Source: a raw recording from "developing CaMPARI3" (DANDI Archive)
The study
CaMPARI is a fluorescent calcium sensor that violet light converts permanently from green to red while calcium is high; it also dims reversibly on binding calcium. The authors expressed CaMPARI1 and candidate variants in mice with viral vectors and compared them by two-photon imaging of living visual cortex.

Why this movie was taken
It is one of many recordings made to compare variants. Mouse phpV14-2 (P60) carries variant 14, delivered by retro-orbital PHP.N-capsid virus. Imaging is at 950 nm, 160 µm deep, during visual stimulation of unstored type and timing. Left: fluorescence, darker when calcium rises. Right: same area, with dimming below each pixel's 85th percentile in the clip, in noise units, shown from black (1) to white (10). The clip runs 0 to 59.6 s in 150 frames, each averaging 12 raw frames (about 0.4 s). It is a 172x172 px crop of a 512x512 field, enlarged 2-fold; crop and excerpt were chosen from the authors' traces, not at random. Smoothing is 0.40 s in time and 1 (left) or 3 (right) raw px. Scale is unrecorded; motion and bleaching are uncorrected. Flickering mottle is noise; movement, bleaching, stray light or vessel shadows can also show.

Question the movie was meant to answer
Does this variant's fluorescence report calcium changes in living cortex during visual stimulation, and if so, where and when?

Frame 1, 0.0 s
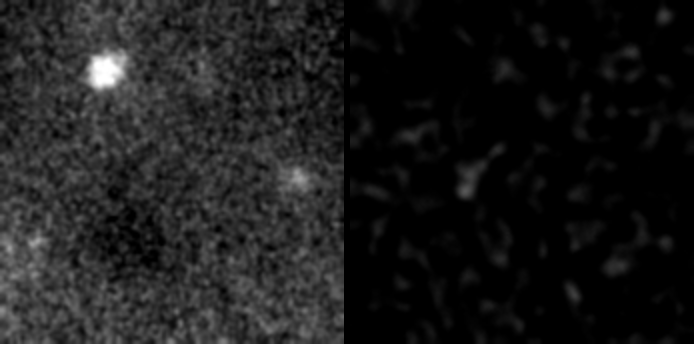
The tissue is upper visual cortex in a living mouse, where neuronal cell bodies sit in a felt of dendrites and axons (neuropil) supplied by blood vessels. PHP.N capsids are known to cross from blood into brain and infect mainly neurons, so these cells probably make CaMPARI variant 14. When a neuron spikes, voltage-gated channels admit calcium; calmodulin in the sensor binds it and the green form dims, recovering as pumps and exchangers clear the calcium. Without violet light the dimming is reversible, so the test is whether visually driven firing appears as brief darkening of particular cells or of neuropil.

At the start, one compact, very bright body, probably a heavily expressing soma, stands out, with a fainter one across the field and weak patches at the opposite edge. This unevenness most likely reflects differing sensor content or focal depth; brightness alone cannot rank calcium levels. The diffuse signal between them probably comes from fine processes, and the broad dim patch may be a vessel shadow or poorly labelled tissue. The dimming map holds only weak scattered mottle, slightly stronger in one small patch beside the dim area, and neither bright body is outlined. No cell shows a convincing calcium rise yet; the field looks near baseline.

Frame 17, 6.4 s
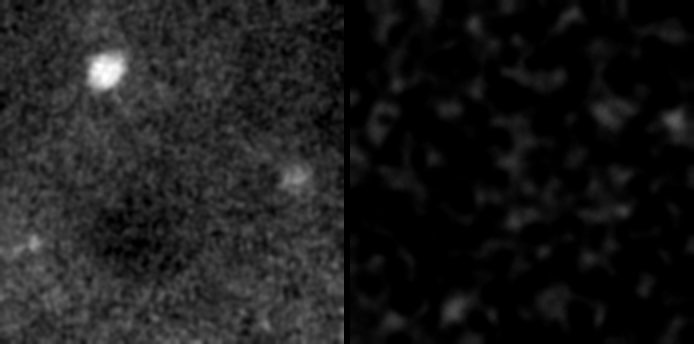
The strongly expressing neuron stays near calcium baseline over these six seconds: its soma never dims as a unit, and only its lower margin is touched at 1.6 to 2.0 s. A burst of spikes would load a whole soma with calcium and should darken it together for several frames. The fainter neuron does dim briefly: at 4.0 to 4.4 s faint dimming fills most of its soma, which loses roughly a tenth to a fifth of its brightness above the surrounding tissue and recovers by 5.2 s. A few spikes could do this, but unlabelled tissue reaches the same strength now and then, so in so dim a cell it lies close to noise. Sparse firing is common in upper-layer visual cortex, and without stimulus times a missing response cannot be interpreted.

The patch beside the dim area was gone within about two seconds and marked no cell, so it was probably noise. Weak, scattered dimming spreads across the neuropil at 1.2 to 1.6 s, thins from about 3 to 6 s, then returns at 6.4 s. Synchronous neuropil input could cause that, but so could a slight shift in focus or a small drop in overall brightness; one frame cannot separate them. If it is neuropil calcium, it should persist or recur.

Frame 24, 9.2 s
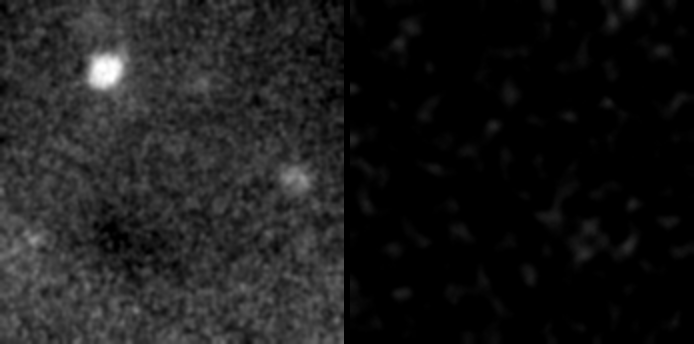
The neurons return to a quiet baseline after at most a brief, weak dip in the surrounding tissue. The faint dimming noted at 6.4 s is slightly stronger at 6.8 s, thins at 7.2 s and is mostly gone from 8.0 s on, so it outlasted a single frame. A short wave of synaptic and axonal calcium in the neuropil could do this, as sensor releases calcium and brightens again. But the dimming stayed patchy and near the noise floor, and its strongest spots lay over tissue with no labelled body.

Meanwhile the strongly expressing cell stays bright and becomes slightly rounder, while a faint spot to its side becomes a little easier to see. Those changes hint at a small shift in tissue position or focus, which could also account for the dip. Neither soma dims as a unit, so no cell shows a spike-driven calcium rise, and a neuropil response remains unproven.

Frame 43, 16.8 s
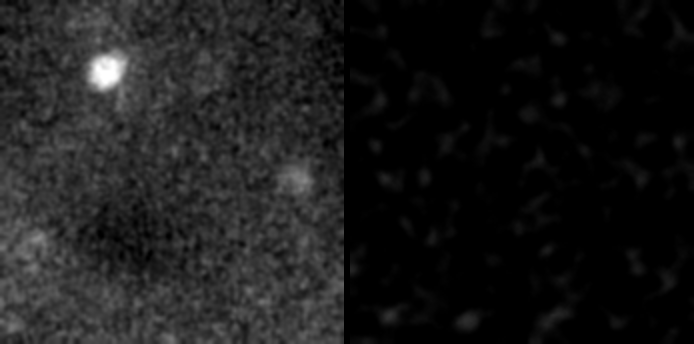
The strongly expressing neuron remains near calcium baseline, while the fainter one dims briefly together with the tissue around it. The faint field-wide dip recurs at 12.8 s and more weakly at 15.6 s, but is sparse at 14.4 s and again now. At 12.8 to 13.2 s dimming lies in a ring over much of the fainter soma, which loses nearly a fifth of its brightness above its surroundings and regains most of it by 13.6 s. The bright cell only dims patchily, mostly at its margins, in these dips.

Recurrence was what I asked of a neuropil signal, yet it does not settle the matter. Shared synaptic drive could return this way and bring a few spikes in the fainter neuron, but a drop common to a cell and its surroundings is also what small focus or brightness fluctuations would give. At 12.8 s the fainter soma and the bright patch beside the dim area also look blurrier, hinting at a slight focus shift. The few stronger spots now lie over tissue without a distinct soma.

The dim area stays in place throughout, which fits a vessel shadow or sparse labelling better than a calcium transient.

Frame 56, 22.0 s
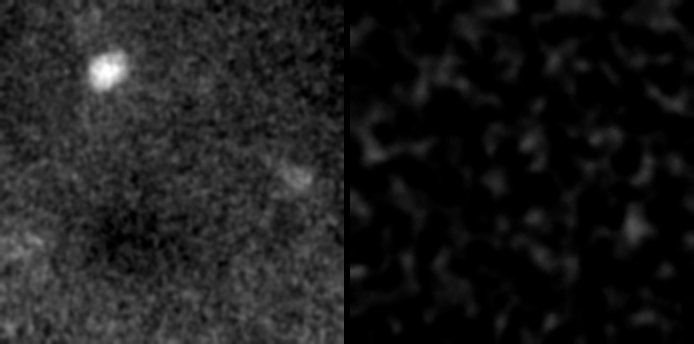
The neurons still show no clear spike-driven calcium rise, but the surrounding tissue enters another weak, widespread dip. Dimming is sparse and shifts from place to place until about 19 s, changes little through 21.2 s, then broadens across the field at 22.0 s. Shared synaptic drive could raise neuropil calcium together in this way, but so could a small drop in overall brightness or a focus shift. The field's strongest dimming lies over unlabelled tissue near the fainter soma, yet part of the dip now overlaps that soma too, as it becomes less round.

The strongly expressing cell deserves watching. It has lost a few percent of its brightness since about 18 s, and from 20.0 s weak dimming stays over and around it, with a slightly less uniform interior at 22.0 s. A slowly growing calcium load from occasional spikes is possible, but so is slow fading or a small focus change, and spots near its margin also fit a slight displacement of a very bright cell. If the cell is truly firing, its whole body should darken over the next few frames while its outline stays put.

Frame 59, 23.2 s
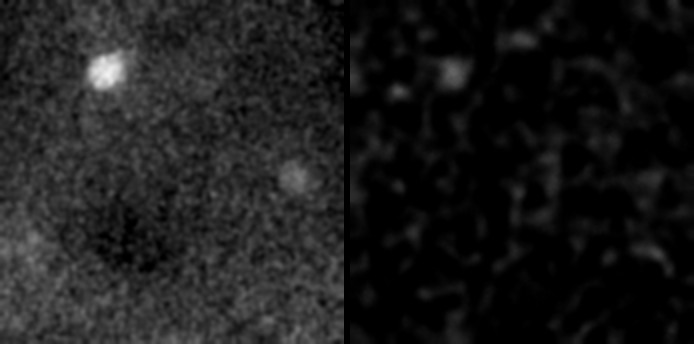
The strongly expressing neuron may now be starting a modest calcium rise, the first candidate in it tied to the whole cell body. Faint dimming at 22.4 s fills the soma at 22.8 s and is stronger at 23.2 s, when the cell is about a tenth dimmer, against its surroundings, than at 17 s. Its centre moves by only a few percent of its width, so a sideways shift cannot explain light lost from the whole soma. Dimming that builds over about a second is what a short run of spikes would produce, as calcium accumulates faster than it is cleared and more sensor enters its dim, calcium-bound state.

The cell is not alone, however. The fainter soma also dims as a unit at 22.4 to 23.2 s, and the neuropil dip that broadened at 22.0 s is deepest at 22.8 s and has barely eased at 23.2 s. Shared network drive could raise calcium in both cells and in the fine processes around them, but a focus change or a small fall in overall brightness would also dim everything at once. If the bright cell has its own calcium load, it should stay dim while the rest recovers.

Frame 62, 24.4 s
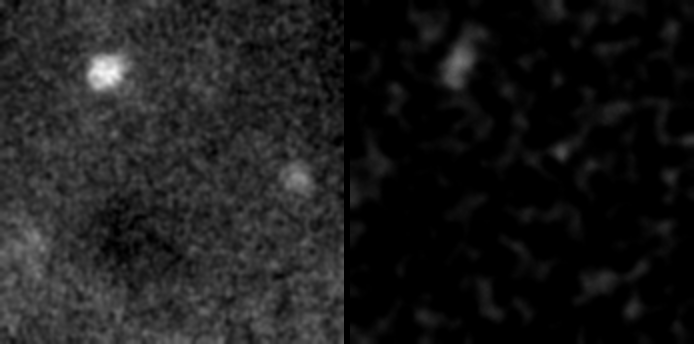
The strongly expressing neuron now dims on its own, which strengthens the case for a calcium rise in that cell. It deepens a little further to its lowest level at 24.0 to 24.4 s, about 14% below its brightness at 17 s, while the fainter soma has already recovered by 24.0 s and the neuropil is brightening again. Continued spiking could hold it there, with calcium entry roughly balancing removal by pumps and exchangers and the sensor staying in its dim, bound state. A drop in overall brightness cannot, because the rest of the field no longer shares it.

The dimming covers the whole soma at 23.6 s; from 24.0 s it also stretches past one margin into tissue where no process is resolved. Calcium in a proximal dendrite could do this, but so could a slight displacement, since a very bright edge turns small movements into apparent dimming. The soma keeps its size and barely moves, so what remains as a rival is mainly a change of depth affecting this cell more than its neighbour.

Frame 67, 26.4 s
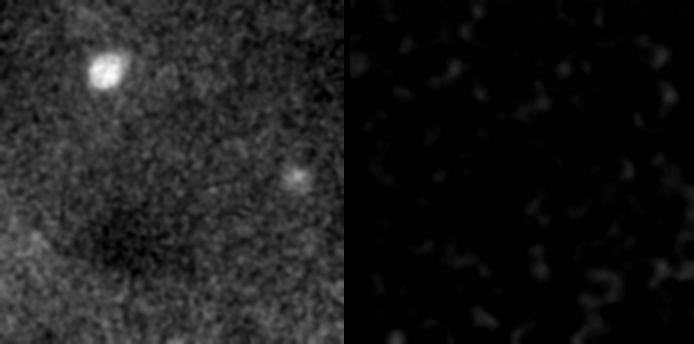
The strongly expressing neuron returns toward baseline, completing the best candidate calcium transient so far. Its dimming is still clear at 24.8 s, drops sharply by 25.2 s, and by 26.0 to 26.4 s only weak traces remain, with the soma fuller and more evenly bright in nearly the same place. If the cell had fired a run of spikes, pumps and exchangers would now be clearing its calcium and the sensor would be releasing it and brightening again, giving an episode of about three seconds.

Recovery in place strengthens the calcium reading, but its shape gives pause. The cell took about two seconds to reach its lowest level and only a little over one to regain its brightness, whereas spike-driven calcium usually rises faster than it falls, and the original CaMPARI lets calcium go slowly (PMC6202339). Accumulation over a spike train could stretch the fall; a cell drifting out of focus and back could look the same. The fainter soma dims off-centre for one or two frames near 25.2 s and brightens by 26.4 s, so small position changes continue. Without stimulus times, the event cannot be called visually driven.

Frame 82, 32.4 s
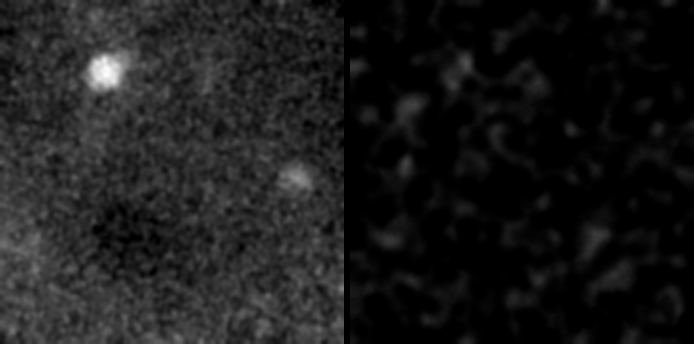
The strongly expressing neuron does not rest quietly after its candidate transient but dims weakly several times. Faint dimming covers its soma at 27.2 to 27.6 s and shrinks to its upper margin by 28.0 s; from 28.8 to 29.6 s the cell is fully bright, so its return to baseline is complete. Dimming then covers its upper part at 30.4 s, most of it at 30.8 to 31.2 s, and broadens again at 32.4 s, when the soma is more than a tenth dimmer than at 29 s. Small calcium loads from a few spikes could come and go like this. The one-sided phases, when the soma also shifts very slightly, fit displacement of a bright edge better, but displacement does not explain loss across the whole soma.

The tissue as a whole is quiet at 31.2 s, then dims weakly and patchily at 32.4 s, much like the earlier dips. Shared neuropil input remains possible, but nothing ties it to activity. The fainter soma dims slightly near 27.6 s and changes outline at 28.4 s, so small focus or position shifts probably continue.

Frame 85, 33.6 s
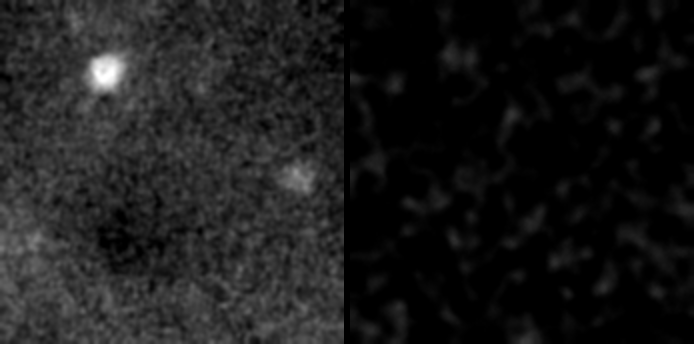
The strongly expressing neuron shows a second, weaker candidate calcium rise that ends within this interval. Dimming covers most of its soma at 32.4 to 32.8 s, centre included, retreats to the upper part at 33.2 s and lies mainly along the upper edge by 33.6 s, when the centre is bright again. A few spikes followed by calcium clearance could give such a dip. Its main phase lasts only about a second, though, and as it fades the cell shifts slightly and the dimming becomes a rim, which fits a small displacement or focus change; calcium diffusing through a soma should keep the interior dim too. It is briefer and less even than the 23 to 25 s episode.

The surrounding tissue eases slowly as the patchy dip from 32.4 s thins. Shared neuropil calcium could decay this fast, yet the remaining spots change place between frames and mark no resolved process, so noise is the simpler reading. The fainter neuron turns more irregular in outline without dimming as a unit, so it gives no sign of firing.

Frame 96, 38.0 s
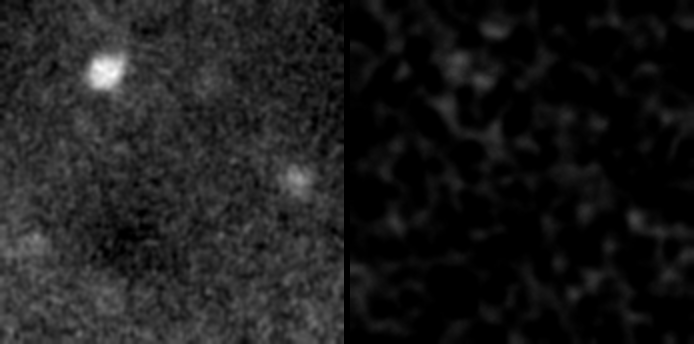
The strongly expressing neuron dims as a whole at 38.0 s, together with another weak, widespread dip in the tissue. Before that it is near baseline but not free of dimming: faint patches cross it, mainly its upper part, from 34.4 to 35.6 s, it clears at 36.4 s, and dimming returns at its upper margin at 37.2 s. By 38.0 s the dimming fills the soma and its interior is less bright, though similar dimming forms a branching chain beyond its margin and spreads across the field. A few spikes or shared neuropil input could produce this, as could a small brightness drop or focus shift. Dimming confined to the soma and lasting would favour firing.

A compact patch in the neuropil below that cell dims at 36.0 and 36.4 s and is gone by 37.2 s. Local calcium in a fine process is possible, but no labelled structure is resolved there, and so brief a spot fits noise. The fainter neuron becomes more compact without dimming as a unit, which again suggests focus or position changes.

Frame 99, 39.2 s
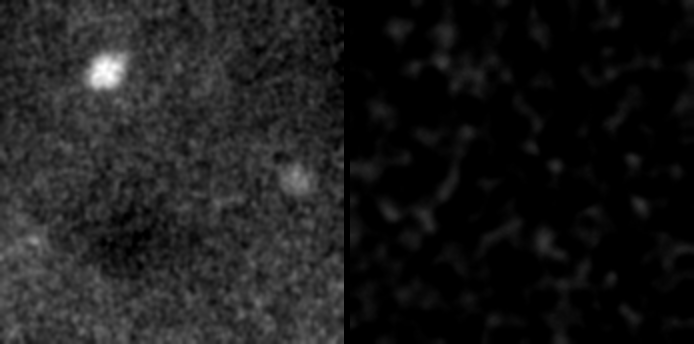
The strongly expressing neuron stays dim for about a second after 38.0 s and then eases, while the tissue around it recovers a little sooner. Dimming still fills its soma at 38.4 s, is nearly as strong at 38.8 s, and is weaker but not gone at 39.2 s, with the cell in place. Confinement to the soma was the test set at 38.0 s, and the cell passes it only in part: it outlasts the field-wide dip by a frame or two, but began with it. A few spikes followed by clearance are possible; a shared brightness or focus change remains as likely.

The branching chain beyond that cell's margin is the most dendrite-like feature: one node strengthens at 38.4 s, then the chain breaks up at 38.8 s and is gone by 39.2 s. Dendritic calcium could fade this quickly, but no labelled process is resolved along the chain, and smoothing can join noise into strands that span neighbouring frames. A new, equally weak strand elsewhere at 39.2 s favours noise. The fainter neuron looks slightly more diffuse, with dimming only beside it, so focus or position shift explains it better than firing.

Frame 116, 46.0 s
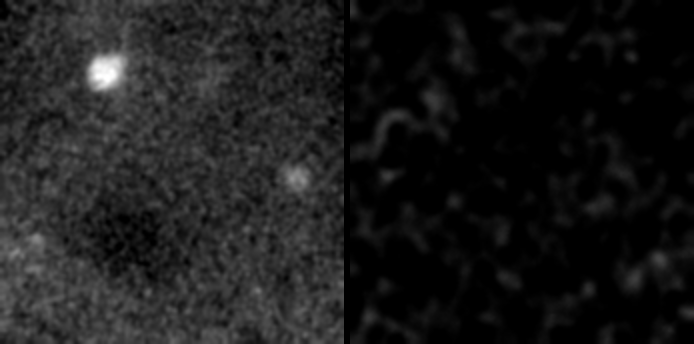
The fainter neuron gives this interval's main event, a brief dip across its cell body. Faint dimming gathers over it from 41.6 s and fills most of the soma at 43.2 to 43.6 s, when it has lost about a quarter of its brightness above the surrounding tissue; it shrinks at 44.0 s and is gone by 44.8 s. A few spikes and quick clearance could do this, and the tissue as a whole does not dip then. But the signal is weak, reached elsewhere by unlabelled tissue, and the outline goes from irregular to compact, so a focus shift is at least as likely.

The strongly expressing cell dims at its margin at 43.6 s, then in a compact spot over its upper part at 44.0 to 44.8 s, the strongest spot in the field, while its lower part stays bright. Calcium should spread through a soma in that time, so slight displacement is likelier.

The neuropil is mottled at 41.6 and 42.4 s, quieter at 44.8 s and patchy at 46.0 s. An arc beside the bright cell appears at 45.6 s and paired spots beyond the fainter neuron at 46.0 s; no labelled process is resolved there, and only persistence would support dendritic or axonal calcium.

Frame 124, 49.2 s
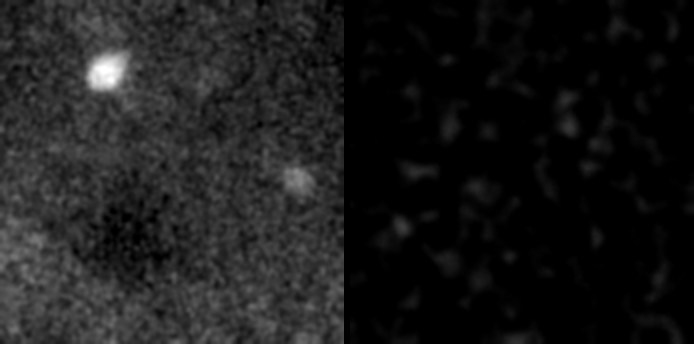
Both labelled neurons dip briefly and weakly, at different times. The fainter one dims across most of its soma at 46.4 to 46.8 s, losing a fifth or less of its brightness above the tissue, and is clear again by 47.6 s. Its second such dip in a few seconds could reflect a few spikes each time, but the strength stays within what unlabelled tissue reaches, and small focus changes in so faint a cell would look alike.

In the strongly expressing cell, faint dimming appears over the upper part of the soma at 47.6 s, broadens at 48.0 s and is gone by 48.8 s. A few spikes followed by quick calcium clearance could do this, but the dip is off-centre and shorter than the 23 to 25 s episode. The soma also shifts slightly then and draws out toward one corner by 49.2 s, so a small shift of the cell or focus is at least as likely.

The arc beside that cell passes my persistence test only in part. Its lower limb remains at 46.4 s, fragments at 47.2 s, then becomes a compact spot that is gone by 48.8 s. Local calcium in a fine process could linger this long, but a changing shape over no resolved process fits noise better. The paired spots fade by 47.2 s.

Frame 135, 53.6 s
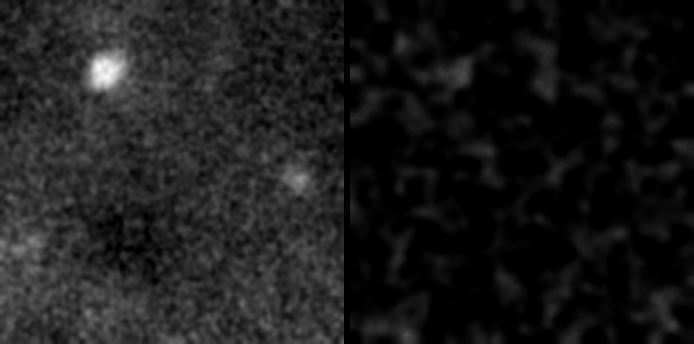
The strongly expressing neuron may be entering another weak calcium rise, its most persistent dimming since the 23 to 25 s episode. Faint dimming sits over its upper part from 50.0 s, stays there in changing shapes through 52.8 s, and broadens to fill the soma at 53.6 s, when its interior looks slightly less bright. Repeated low-rate spikes could hold calcium a little above rest, with entry nearly matching removal.

Other explanations remain strong. The cell is by now nearly a tenth dimmer than in the opening seconds, so part of this steady dimming is slow fading measured against its brighter start; bleaching, a creeping focus change or a slowly rising resting calcium could each cause that. For most of the interval the dimming is off-centre, and the soma loses the drawn-out corner it had at 49.2 s, so a small shift could dim that edge. The final broadening coincides with a fall across the whole tissue, including an equally strong patch over tissue with no resolved soma. The fainter neuron is at its fullest at 51 to 52 s and then weakens from 53.2 s with the tissue, with dimming only around its rim. Recovery of the bright soma in place would support calcium.

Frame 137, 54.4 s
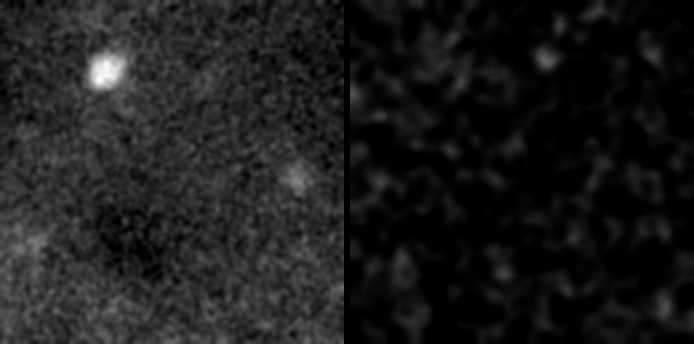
The whole tissue reaches its deepest shared dip so far, and both labelled neurons dim with it, so the bright neuron's candidate calcium rise cannot be separated from its surroundings. Dimming still fills much of the strongly expressing soma at 54.0 s, then weakens by 54.4 s toward the lower part, while the cell stays in place and looks rounder and more evenly bright. Calcium clearance after a few spikes, with the sensor brightening again, could do this. But full-soma dimming lasted only about two frames, was no stronger than patches elsewhere, and the rounder outline allows a slight focus shift. It remains weaker evidence than the 23 to 25 s episode.

The fainter neuron looks more diffuse and about a fifth dimmer than two seconds earlier, with dimming around most of its rim. A surge of shared synaptic drive could touch both cells and the neuropil together; a small brightness or focus change could too, and the simultaneity favours it.

The strongest dimming now is a compact spot in the neuropil well to one side, smaller than the bright soma. It condenses from a diffuse strand over these frames and overlies no resolved cell. Noise is as likely as calcium in a fine process unless it persists.

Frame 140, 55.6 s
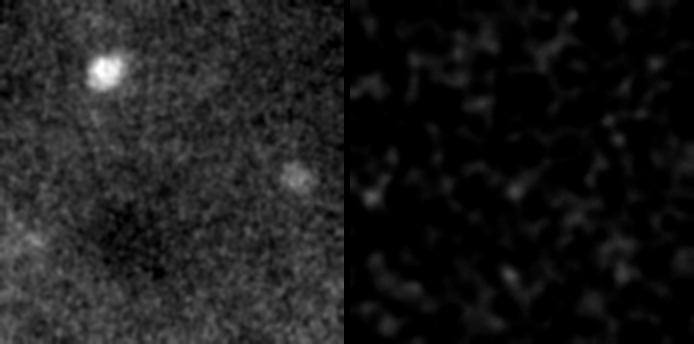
The tissue comes slowly out of its shared dip, and the strongly expressing neuron brightens with it without a renewed rise. The neuropil stays low through about 55.2 s and recovers at 55.6 s. Over the bright soma a weak spot remains on the lower part at 54.8 s, clearer dimming lies beyond its margin at 55.2 s, and by 55.6 s only a faint, diffuse trace covers it, no more than its slow fading would leave. Clearance after a few spikes could end this way, but dimming that breaks into shifting spots and follows the field fits a shared change or slight displacement as well, so this candidate stays weak.

The compact neuropil spot to one side fades within about a second and is gone by 55.6 s, failing the persistence test. Near the field's edge, above the bright patch beside the dim area, another focus lasts throughout, but it curves into an arc at 55.2 s and then condenses lower down. Calcium in a fine process is possible, yet the changing shape over no resolved structure favours noise.

The fainter neuron becomes rounder and clearer as its faint dimming thins. Falling calcium could brighten it, but sharper edges and the recovery of the whole field point more to focus or overall brightness.

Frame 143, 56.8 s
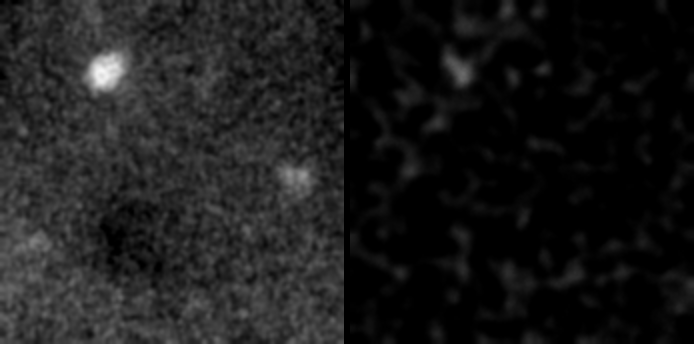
The strongly expressing neuron may be starting a new calcium rise, and this one begins more cleanly than the last. Faint dimming appears over its soma at 56.0 s, strengthens there at 56.4 s and covers more of it by 56.8 s, while the cell stays in place and its interior looks slightly patchier and less bright. A short run of spikes could do this, with calcium entering faster than it is cleared and moving more sensor into its dim state.

The surrounding tissue quietens at 56.0 and 56.4 s as the soma's dimming builds, so an overall brightness drop explains the onset poorly. Mottle returns at 56.8 s but is weaker than the dimming at the soma. The drop is small all the same: the cell as a whole loses only a few percent, and its slow fading makes every late dip look larger.

Movement remains a rival: the dimming now stretches toward the soma's upper margin, the soma's outline is slightly longer, and the fainter neuron turns irregular without dimming as a unit. Spread across the whole soma, then recovery in place, would favour calcium. The arc near the field's edge is gone, which fits noise.

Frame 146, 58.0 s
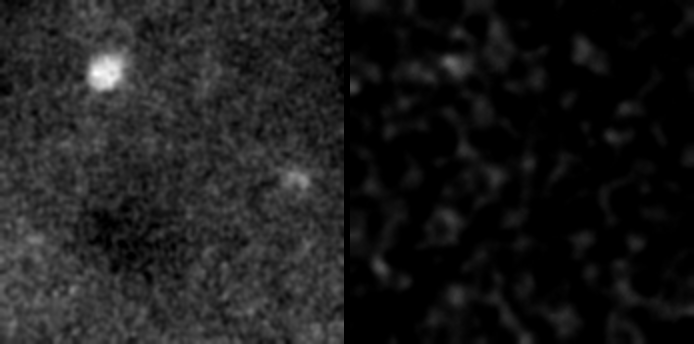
The strongly expressing neuron keeps its possible calcium rise, now about two seconds old, but the signal does not recover and becomes lopsided. Dimming fills most of the upper soma in two strong lobes at 57.2 s, when it is well above anything in the surrounding tissue, then concentrates over the upper part at 57.6 s and stays there at 58.0 s, while the lower part brightens. Continued low-rate spiking could keep calcium slightly raised, with entry balancing removal, but somatic calcium should even out by diffusion within this time. Lasting dimming on one side therefore points more to a slight shift or tilt in focus, especially as the soma looks rounder and more compact by 58.0 s.

The surrounding tissue also loses the quiet that made the onset persuasive: weak patches spread across the field from 57.2 s, as in earlier dips. Shared neuropil input is possible, but they follow no resolved process. The fainter neuron looks smaller and weaker at 58.0 s with only a trace of dimming, which favours a focus change. This candidate remains weaker than the 23 to 25 s episode.

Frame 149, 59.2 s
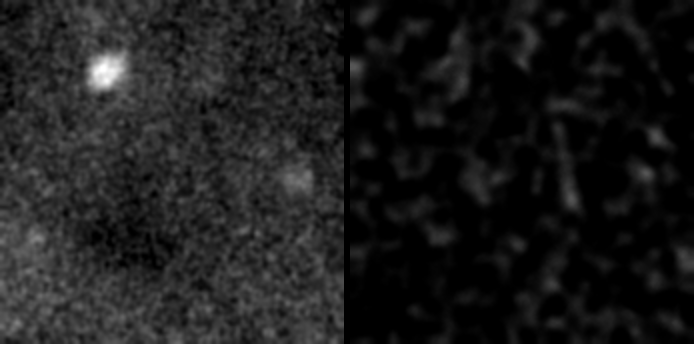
The strongly expressing neuron stays modestly dim instead of recovering, and the fainter neuron now dims too. In the bright cell, dimming is strongest over the upper part at 58.4 s, loses that peak at 58.8 s and by 59.2 s is a weaker, streaky cover over most of the soma that runs past its margins, while the soma keeps a bright centre and draws out toward one corner, as at 49.2 s. Calcium evening out through the cell could contribute, but slow fading plus slight displacement fits as well.

The fainter neuron is dimmed in two lobes across its soma at 58.4 s, more strongly at 58.8 and 59.2 s, as it turns darker and more diffuse. Dimming this strong over a cell-sized area is uncommon in unlabelled tissue, so a small calcium load is possible; the blur, and a neuropil dip building at the same time, suggest defocus or a shared change instead. A straight strand between the two cells resembles a dendrite or axon, yet no labelled process is resolved there.

As the clip nears its end, the 23 to 25 s episode remains the best calcium candidate. It is not proven, and nothing here can be tied to visual stimulation.

